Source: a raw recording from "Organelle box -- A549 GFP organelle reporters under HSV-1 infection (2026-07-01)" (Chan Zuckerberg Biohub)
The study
Live A549 human lung adenocarcinoma cells, each well carrying one GFP-tagged organelle marker, are left uninfected or infected with mCherry-tagged herpes simplex virus 1 (HSV-1) at MOI 3 and imaged by spinning-disk confocal.

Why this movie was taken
It is one field of the uninfected control (well A2, 9 fields) for the H2BC21 marker; infected fields come from well B2. The collection pairs organelle reporters with and without virus; this field was not chosen for what it shows. Top left: GFP-H2BC21 (chromatin), maximum projection that may not span the cells' whole depth. Top right: label-free phase, one plane, reconstructed from brightfield. Bottom left: viral mCherry channel, one plane; no virus was added here. Bottom right: Hoechst (DNA), one plane. Seven frames, at 0, 3, 6, 9, 12, 15 and 18 h after virus was added to the infected wells; 0.351 µm per pixel. Cells can move, divide or detach unseen between frames. Fluorescence is reduced in size, at fixed contrast with gamma 0.7; the brightest parts can saturate. Bleaching, drift and focus are uncorrected. Fields of one well may overlap and are not independent replicates.

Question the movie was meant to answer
Without virus, what happens over 18 h to the cells, their nuclei and their chromatin signal, as a baseline for the infected wells?

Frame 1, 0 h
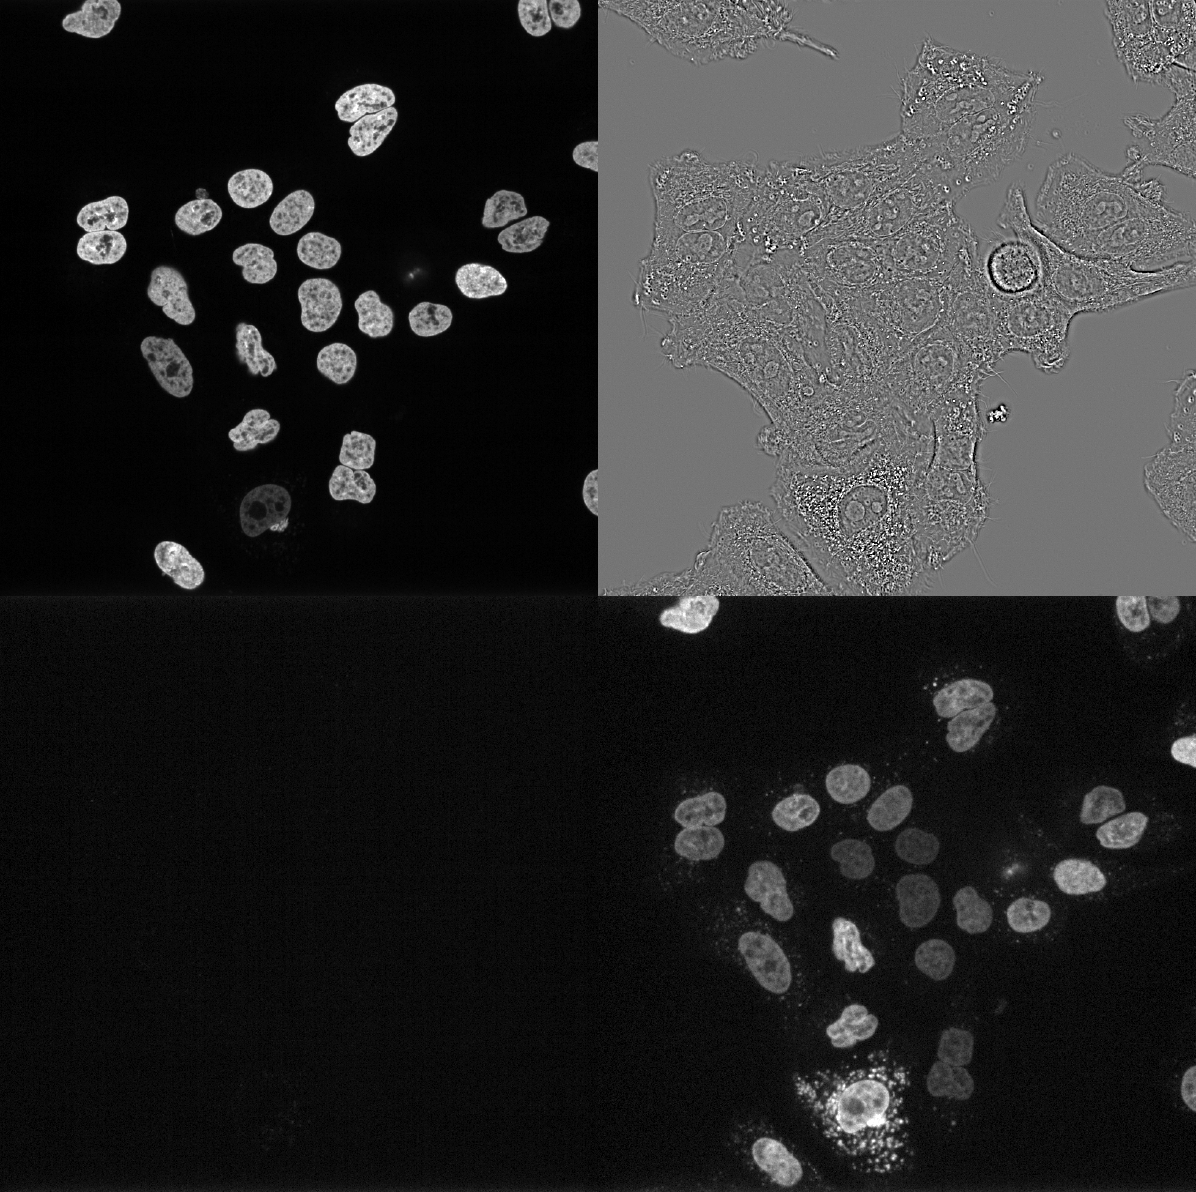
These are A549 lung adenocarcinoma cells, an epithelial line that spreads in cohesive islands and keeps cycling. GFP-H2BC21 is a core histone that packages DNA into nucleosomes, so it reports where chromatin lies and how compact it is; Hoechst reports DNA independently. HSV-1 replicates in the nucleus and is known from other work to push host chromatin to the periphery. This uninfected field shows what growth, division and 18 h of imaging do alone.

At the start most cells are in interphase, flattened in one island with smaller groups nearby. Their nuclei hold finely textured chromatin interrupted by dark holes, the larger ones matching nucleoli in phase. Several nuclei are lobed or folded, and one has a small satellite body, probably a micronucleus, reflecting the line's unstable genome. Close pairs may be recent daughters or binucleate cells. One rounded cell with only a faint chromatin smear is probably mitotic, its chromosomes mostly above the imaged depth, though a dying cell could look similar.

One large, granular cell has dim H2B, big nucleoli and Hoechst-filled cytoplasmic granules, perhaps lysosomes in a stressed or senescent cell. Hoechst varies more between central nuclei and their neighbours than H2B does, suggesting uneven dye uptake or efflux rather than DNA content. The viral channel is essentially empty, as expected.

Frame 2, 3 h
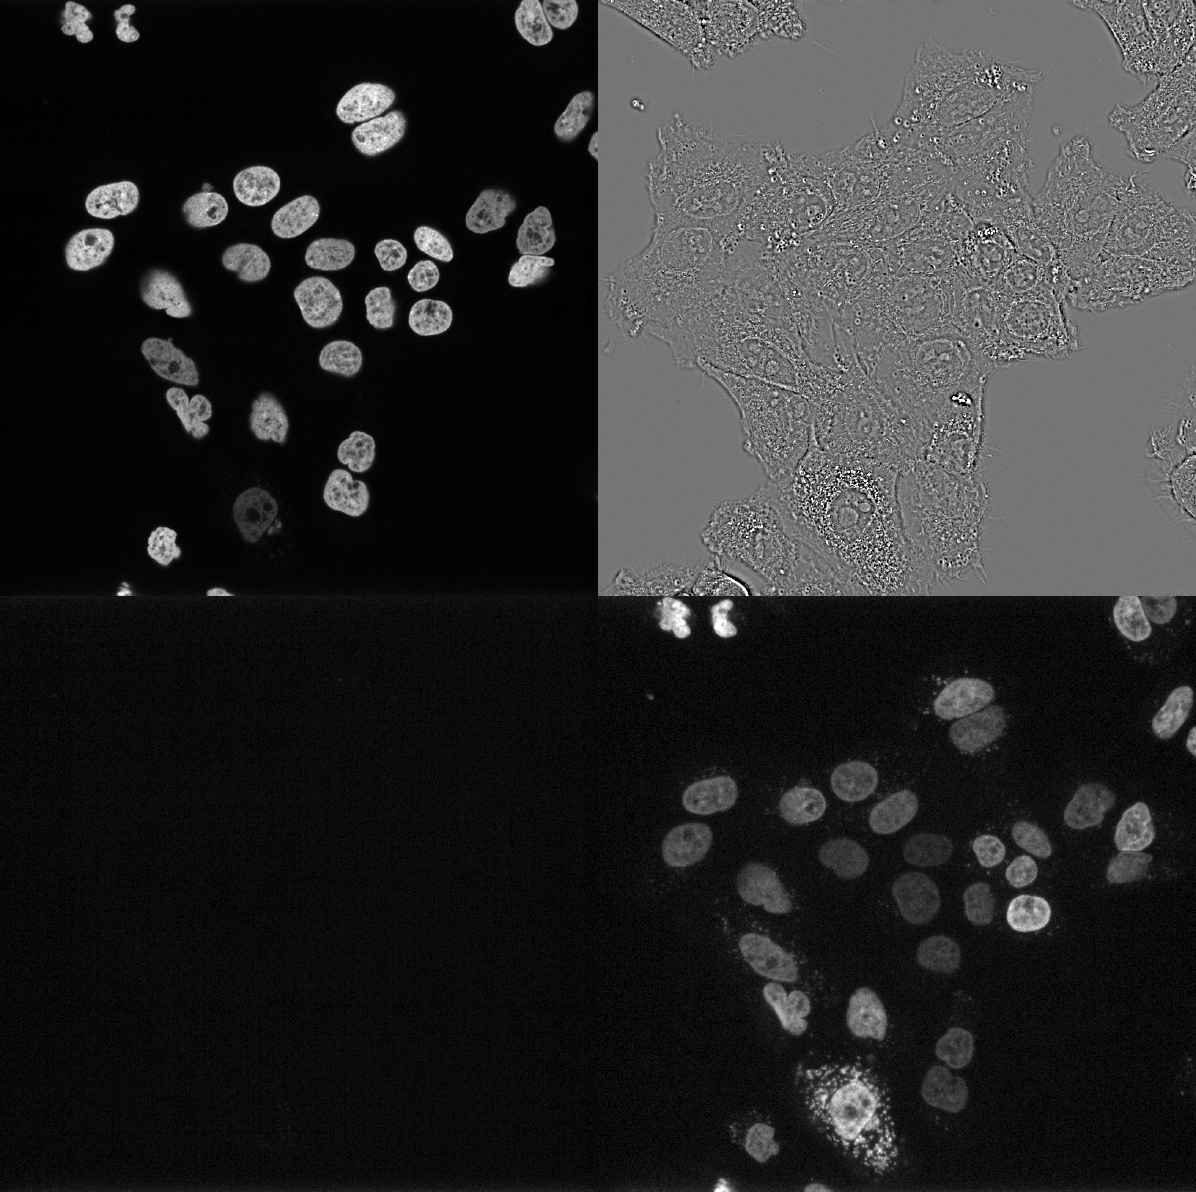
The culture is cycling normally. The rounded cell's site is now occupied by flattened cells with two small, compact nuclei of about 110 µm² each, closely matched in size, H2B and Hoechst. These are most likely its daughters, back in interphase with chromatin packed inside reformed envelopes. That favours mitosis over death, although the division fell between frames.

The elongated neighbour beside it has probably divided too. Its unusually H2B-bright nucleus is gone, and two equally bright nuclei with near-identical H2B and Hoechst totals lie about 35 µm apart. At the top edge, two small, irregular nuclei stand where one larger nucleus stood, probably daughters still rebuilding their nuclei. Their intense Hoechst matches what the parent nucleus already showed, so it marks lineage rather than condensation. Near the bottom edge one nucleus has shrunk to about half its H2B, suggesting another division with the sister at the field edge.

The close pair at the island's far edge has separated; recent sisters crawling apart seem likely. The strongly lobed nuclei have shifted and reshaped, as moving cells deform them. The granular cell persists. No viral signal accompanies these changes, so division and nuclear deformation belong to the baseline.

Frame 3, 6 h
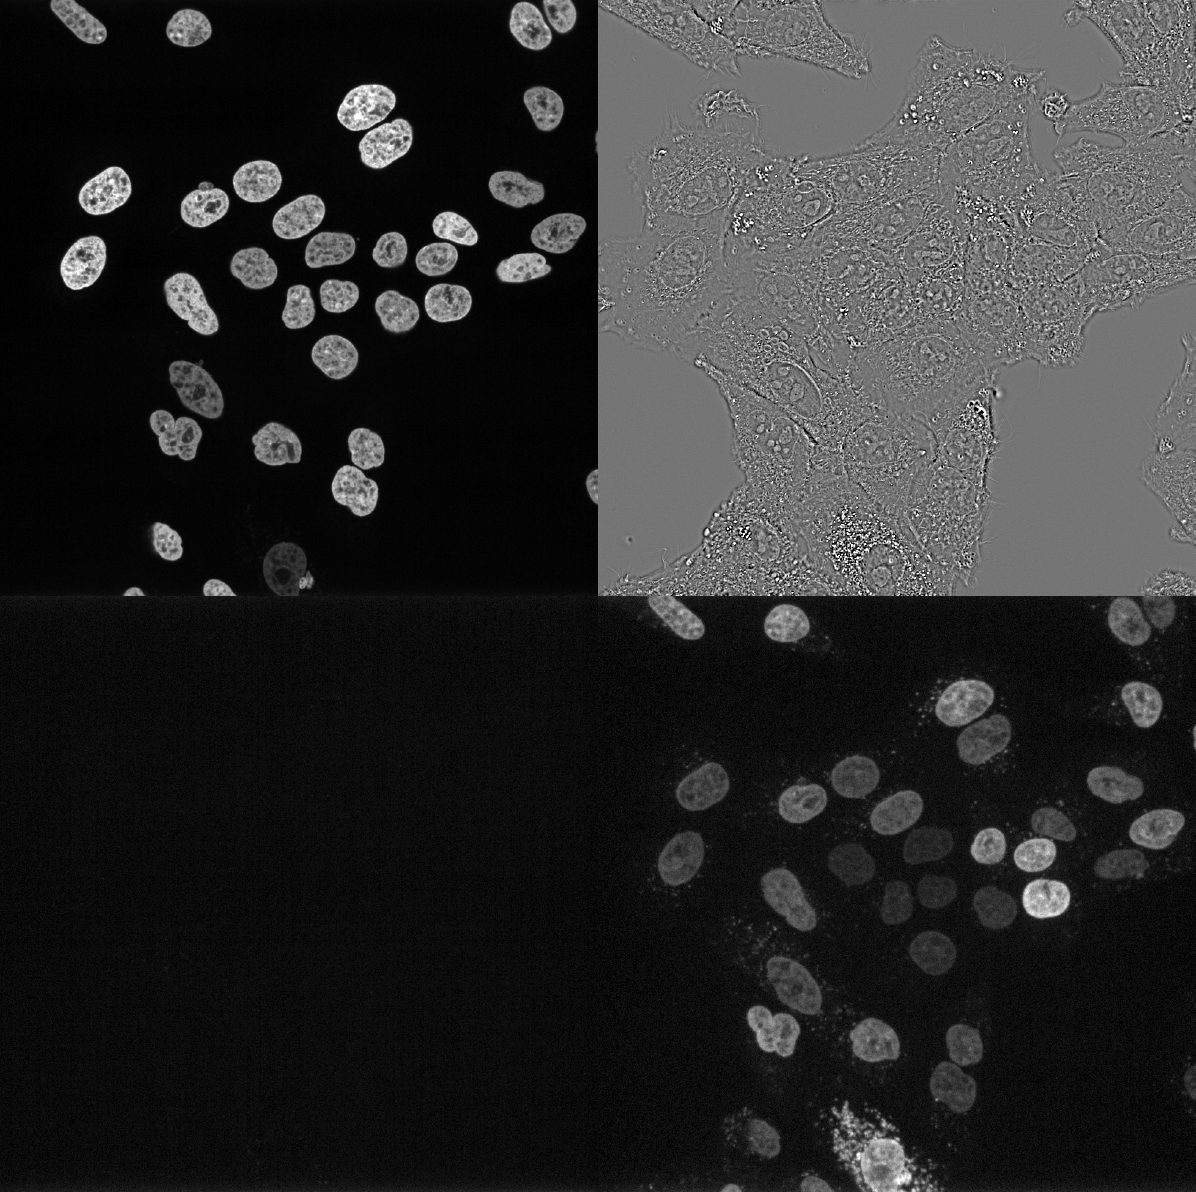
The culture keeps cycling, and the earlier daughters are moving through early interphase. In the central island, one large nucleus has been replaced by two small neighbours that share its low Hoechst signal and split its H2B almost equally, so this cell most likely divided between frames and passed its dye level to both daughters. That fits Hoechst differences reflecting uptake or efflux in each cell rather than DNA content. One undivided nucleus beside the first daughters supports this: its total Hoechst has more than doubled since 0 h, far more than its H2B.

At the top edge, the two small, irregular nuclei are now smooth and separated. One that lies wholly in view has grown from about 95 to 180 µm² with nearly the same total Hoechst, so the same DNA now fills a larger nucleus; both remain among the brighter nuclei in Hoechst. This supports post-mitotic chromosome decondensation and nuclear growth, followed by the sisters spreading apart. The first daughters also have larger nuclei, at about 135 and 155 µm², as expected with nuclear import and chromatin unfolding.

The multilobed nucleus has reshaped again without fragmenting, the satellite body persists, and the granular cell has migrated toward the bottom edge. Chromatin looks crisper in many nuclei at once, which probably reflects better focus rather than reorganization. The viral channel shows no viral signal.

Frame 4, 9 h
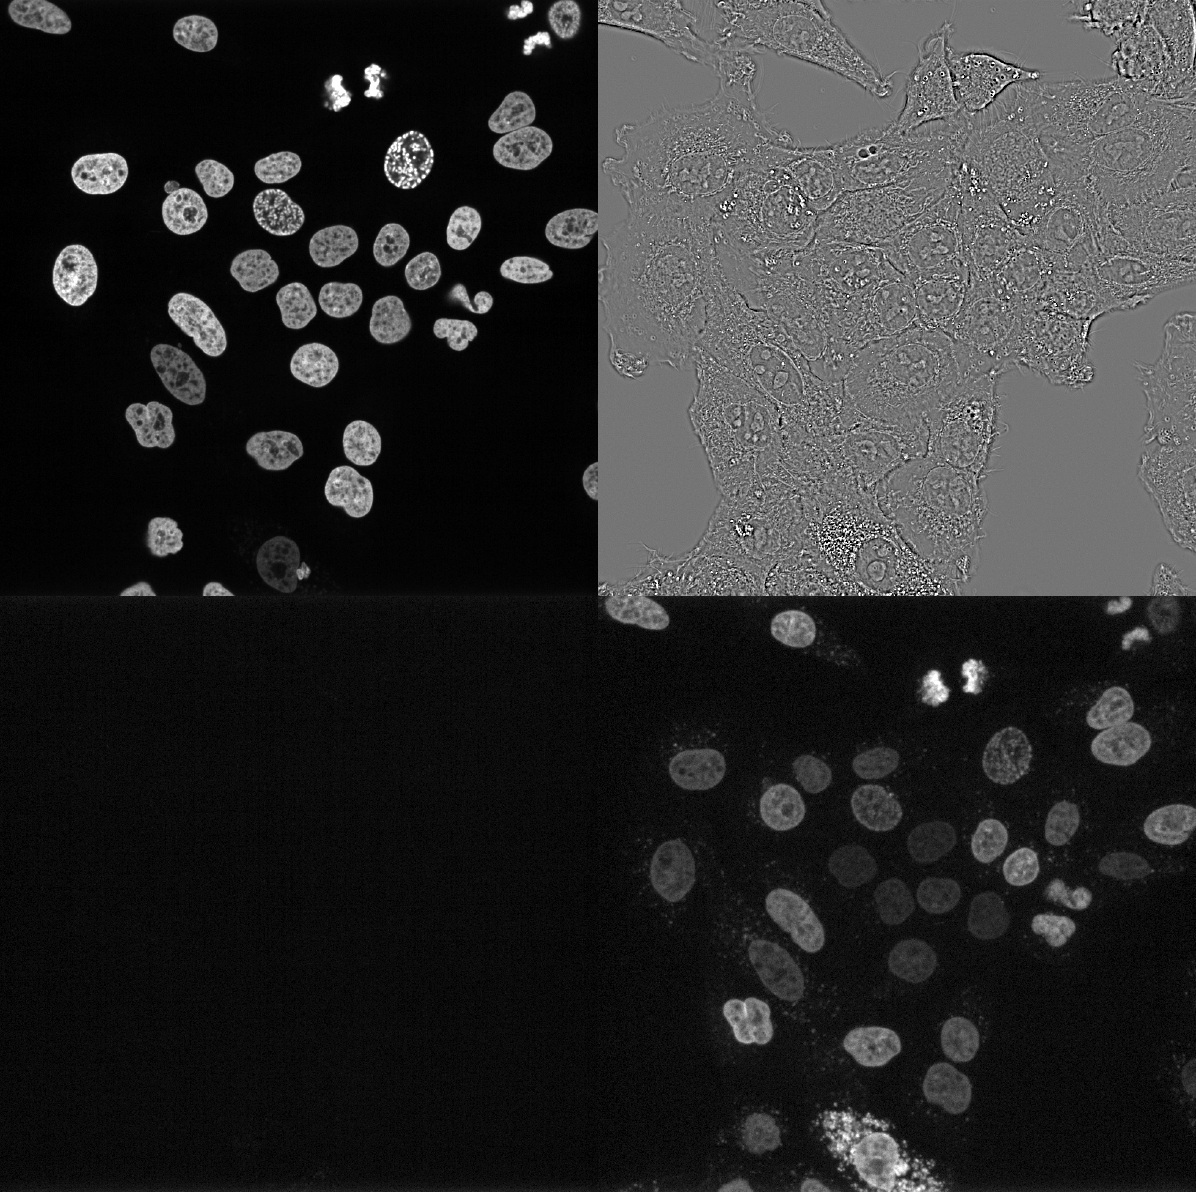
Several cells are passing through mitosis at once. At the island's upper border, two bright, irregular chromosome masses lie in adjacent small cells, so this cell is probably in telophase with cytokinesis well advanced. A similar pair at the upper edge replaces one interphase nucleus and is probably in anaphase or telophase. H2B and Hoechst both brighten as chromosomes pack tightly.

Two intact oval nuclei now hold coarse chromatin beads, many along the rim. This fits prophase, when condensins compact chromosomes before the envelope breaks down, and Hoechst shows the same beads most clearly in one of them. Such peripheral chromatin needs no virus, which matters for the infected comparison.

In the upper island, two smaller nuclei replace one and each carries half its Hoechst, so this cell divided unseen. The nucleus brightest in Hoechst has also given way to two, one lobed and one twisted like a dumbbell. Their equally strong Hoechst and granular, incompletely spread cells suggest very recent daughters whose nuclei are still reforming. The twist may mark a stretched chromatin bridge, though early death could also deform a nucleus. No viral signal appears.

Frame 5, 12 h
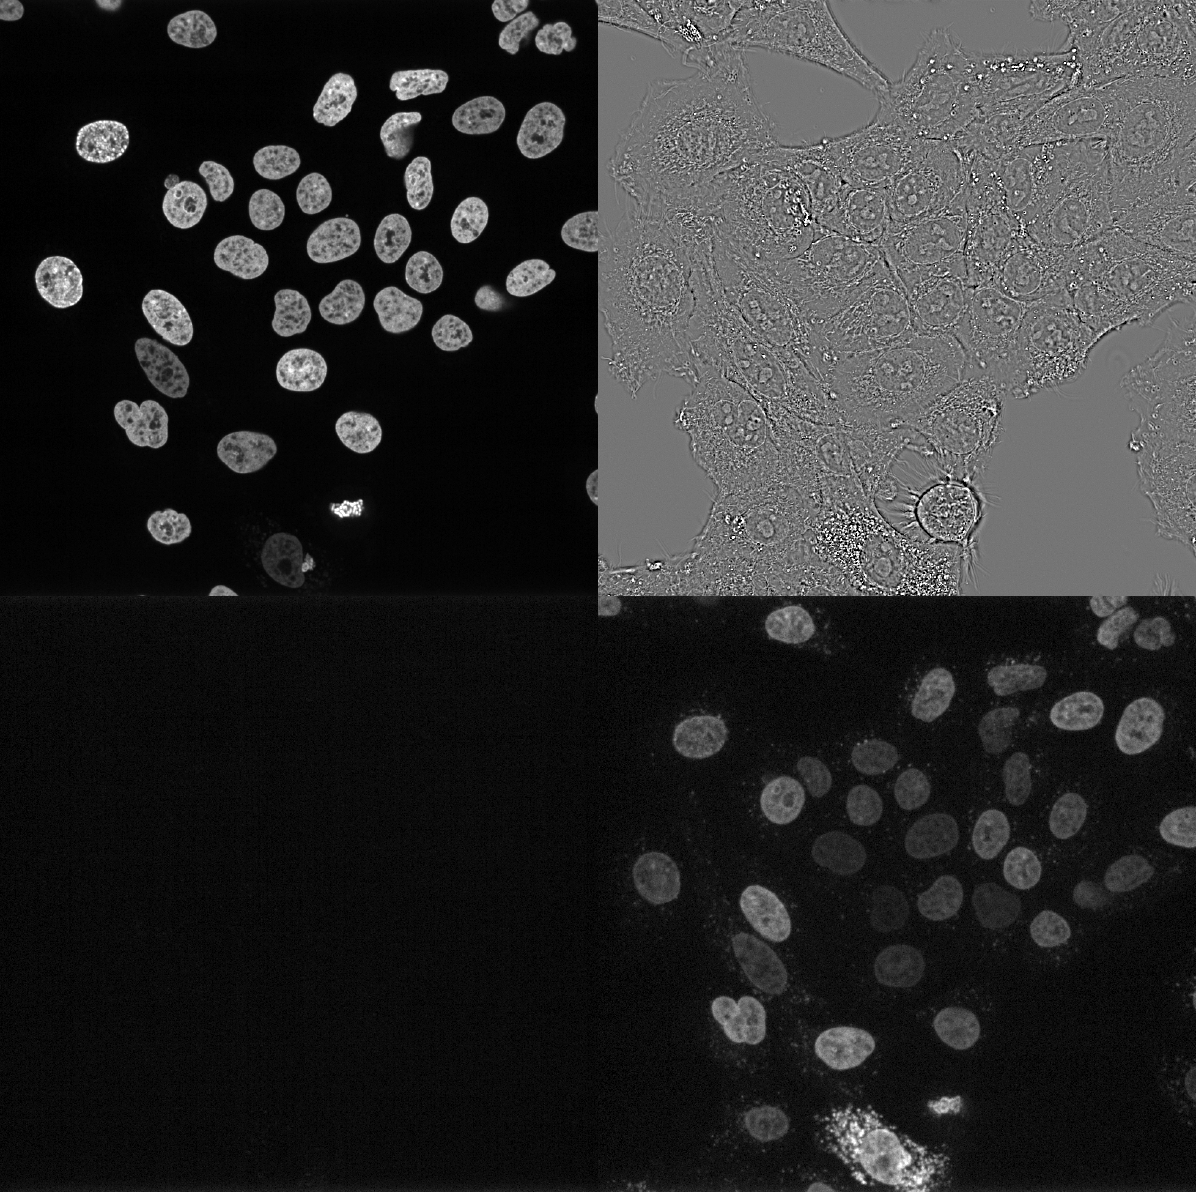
Mitosis is running to completion, and new cells are entering it. Near the granular cell, one of two neighbouring nuclei has become a compact bar of H2B and Hoechst inside a rounded cell. This is most likely a metaphase plate seen edge-on, and the retraction fibres still anchoring the cell to the substrate argue against death.

Of the two beaded nuclei, one has given way to two small nuclei and the other probably to a separated pair, each with similar H2B and Hoechst within the pair, supporting the prophase reading. The telophase cells on the upper border have flattened, and their nuclei are finely textured again, so condensation, segregation and decondensation fit within about six hours.

Two nuclei at the island's outer edge are now changing. One has bright H2B beads along its rim, probably early prophase, and the other has a brighter rim with a few coarse spots, perhaps an earlier stage; Hoechst shows the beads poorly. The lobed nucleus has rounded up with normal texture, favouring a recovered daughter. Its twisted sister is probably the small, blurred nucleus now nearby; its dim Hoechst may only reflect lying outside the single imaged plane, so its fate is uncertain. No viral signal appears.

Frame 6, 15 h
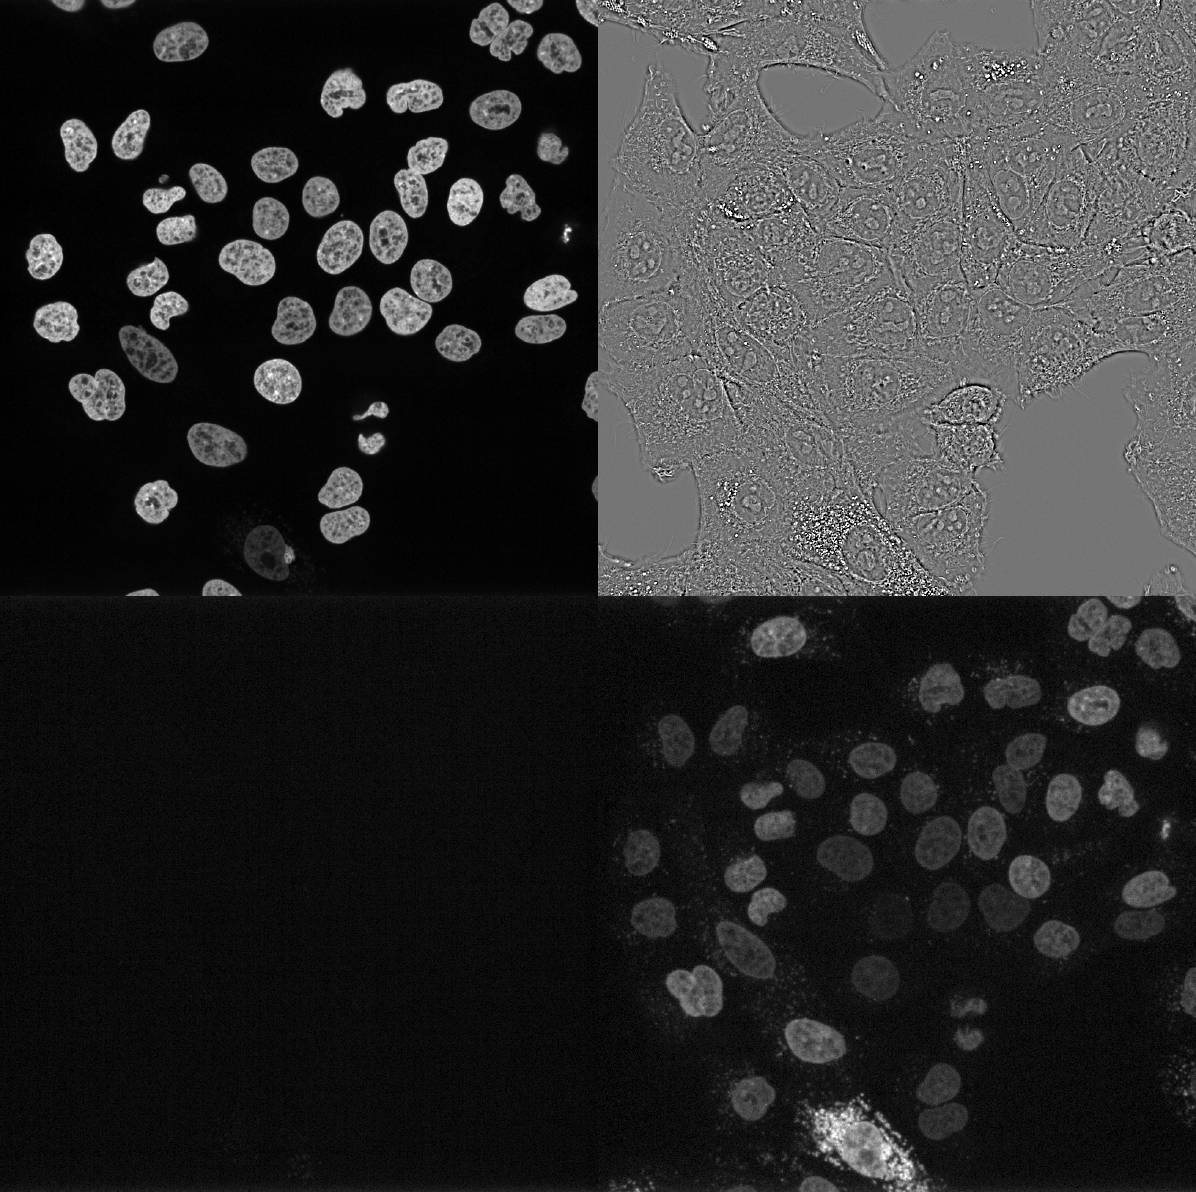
A burst of divisions has passed through the culture, with about seven cells replaced by daughter pairs in three hours. The metaphase cell now gives two flattened daughters with matching interphase nuclei, confirming the plate. Just above it, an interphase nucleus has been replaced by two small, dense ones in still-raised, adjoining cells, so this cell has only recently exited mitosis. One daughter nucleus has a thin tail, perhaps from a stretched chromatin bridge.

Both changing nuclei at the island's outer edge have been replaced by separated pairs, supporting prophase even where Hoechst showed the beads poorly. Two nuclei that looked plainly interphase, a long one inside that edge and a large one toward the right edge, have also become matched small pairs, the latter irregular in outline. The nucleus with the satellite body has apparently divided too: a smaller satellite remains beside one of two compact nuclei, so the micronucleus probably persisted or re-formed from missegregated chromatin.

At the right edge, a rounded cell holds a compact chromatin bar, probably another metaphase plate. The blurred nucleus may be the new flat one nearby, though its fate stays unclear. The granular cell persists. Very faint specks in the viral channel lie over it, as they did at 0 h, which points to autofluorescence.

